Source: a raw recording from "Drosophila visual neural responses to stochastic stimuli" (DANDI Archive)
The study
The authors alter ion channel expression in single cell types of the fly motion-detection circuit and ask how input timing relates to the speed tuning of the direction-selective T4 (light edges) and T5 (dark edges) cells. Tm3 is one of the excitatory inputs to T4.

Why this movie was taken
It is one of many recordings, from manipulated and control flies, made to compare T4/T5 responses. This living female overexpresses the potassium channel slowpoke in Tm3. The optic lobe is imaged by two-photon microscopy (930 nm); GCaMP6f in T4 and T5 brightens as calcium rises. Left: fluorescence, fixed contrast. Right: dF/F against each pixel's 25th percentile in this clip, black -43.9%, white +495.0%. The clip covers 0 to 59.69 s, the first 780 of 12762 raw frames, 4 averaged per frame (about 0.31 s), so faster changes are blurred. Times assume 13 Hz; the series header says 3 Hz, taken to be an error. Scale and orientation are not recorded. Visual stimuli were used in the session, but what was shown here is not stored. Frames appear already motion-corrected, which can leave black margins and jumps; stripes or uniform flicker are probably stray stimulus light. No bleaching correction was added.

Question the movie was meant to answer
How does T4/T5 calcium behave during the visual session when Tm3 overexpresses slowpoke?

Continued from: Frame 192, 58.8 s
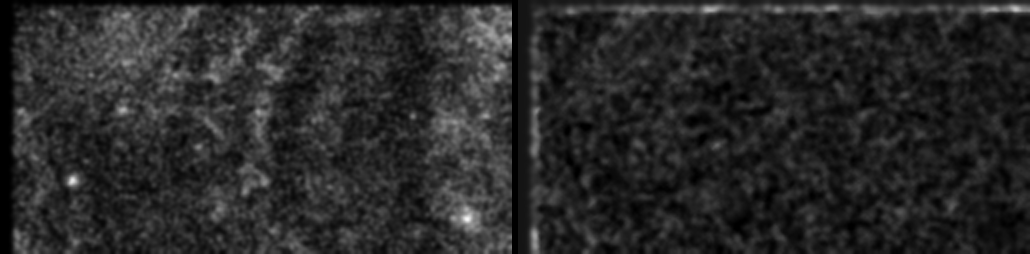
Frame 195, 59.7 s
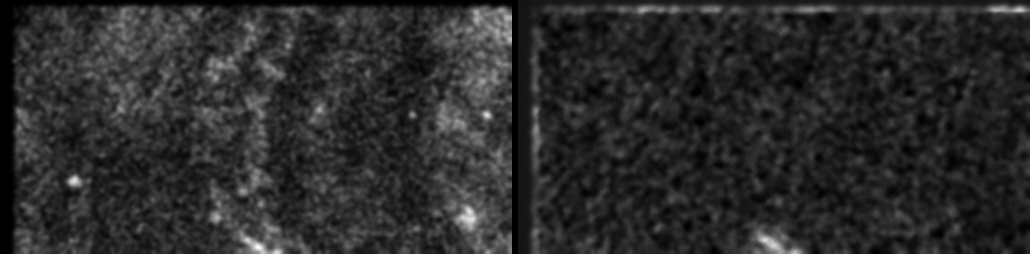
Calcium rises sharply in one short T4/T5 segment at the edge of the imaged tissue, probably the start of a fifth wave. A beaded, oblique neurite is already faintly visible there from 59.1 s, but GCaMP6f dF/F stays at noise through 59.4 s, so those strands were at or near rest. Within the next 0.3 s the segment brightens several-fold while the standing bright spots keep their places, which favours calcium entry over a focal shift, although a small one may contribute. The faint patches noted at 58.8 s are gone by 59.1 s and lie elsewhere, so they were not the onset.

This is the segment where the first wave began, 48.3 s earlier, and the background light has again been climbing for about three seconds. The cells are therefore probably seeing the same bright edge repeated, after a dark edge and then a bright and dark pair moving the other way. Only one active frame is available, so direction and spread are not yet visible, but a chance event at this place and time is unlikely. T4 cells would again be the likelier responders, which shows that they remain excitable with slowpoke overexpressed in Tm3; it does not show what slowpoke changes.

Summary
T4 and T5 cells compare inputs from neighbouring eye columns with different delays, so they respond best to edges moving in their preferred direction. T4 detects light edges, with Tm3 among its excitatory inputs; T5 detects dark ones. Here GCaMP6f shows both populations mostly at rest, interrupted by calcium waves that begin at 11.4, 22.8, 32.0 and 45.8 s; a fifth rise starts at 59.7 s, as the clip ends. Each wave passes from swelling to swelling, crossing the same stretch in a little over a second, and single sites stay strongly active for about 0.6 s. The first two waves run one way in one layer; the third and fourth run the opposite way in the layer beside it. An even background, probably stray display light, rises during the first, third and fifth events and falls during the second and fourth. This suggests bright edges driving T4, alternating with dark edges driving T5, first in one direction and then in the other. The stimulus record is missing, so this remains an inference, and times assume 13 Hz.

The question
The movie answers this partly. With slowpoke overexpressed in Tm3, T4/T5 calcium stays low for seconds during steady light, then rises several-fold in brief, advancing waves. Rest is seen at 0.0 s, the end of the first wave at 13.2 s, strong responses at 34.5 and 46.5 s, and a new rise at 59.7 s. The waves during rising light, probably T4, are as strong as those during falling light, so T4 drive is not abolished. In other work, blocking Tm3 cost the motion pathway only its sensitivity to fast edges (PMC5582866). Three control flies show the same light cycle and activity in mostly the same phases, so the waves are almost certainly visually driven. What slowpoke changes is not answered: other flies are imaged in different planes, edge speeds are unknown, and 0.31 s averaging and the saturated dF/F scale hide fine timing and peak size.

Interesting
First, layer and direction of travel switch together between the first two waves and the next two. Neighbouring lobula plate layers prefer opposite directions in pairs, so the movie probably shows two such layers, each shared by T4 and T5. Confidence is high in the pattern, moderate in the cause; edges of known direction with layers identified would test it.

Second, a broad, branched band beyond these layers is active almost only in the second and fourth waves, in both directions of travel. It could be T5 dendrites in the lobula, where all four subtypes mix. Confidence is moderate; light-only and dark-only edges with split T4 and T5 drivers would test it.

Third, the layer used by the fourth wave brightens weakly again from 48.0 to 49.2 s and fades by about 53 s; a fainter rise there follows the second wave, none the first or third. Tissue elsewhere does not change, so focus is unlikely. A weak response to darkening or late calcium entry is possible. Confidence is moderate that it is real, low on cause; repeated timed trials would test it.

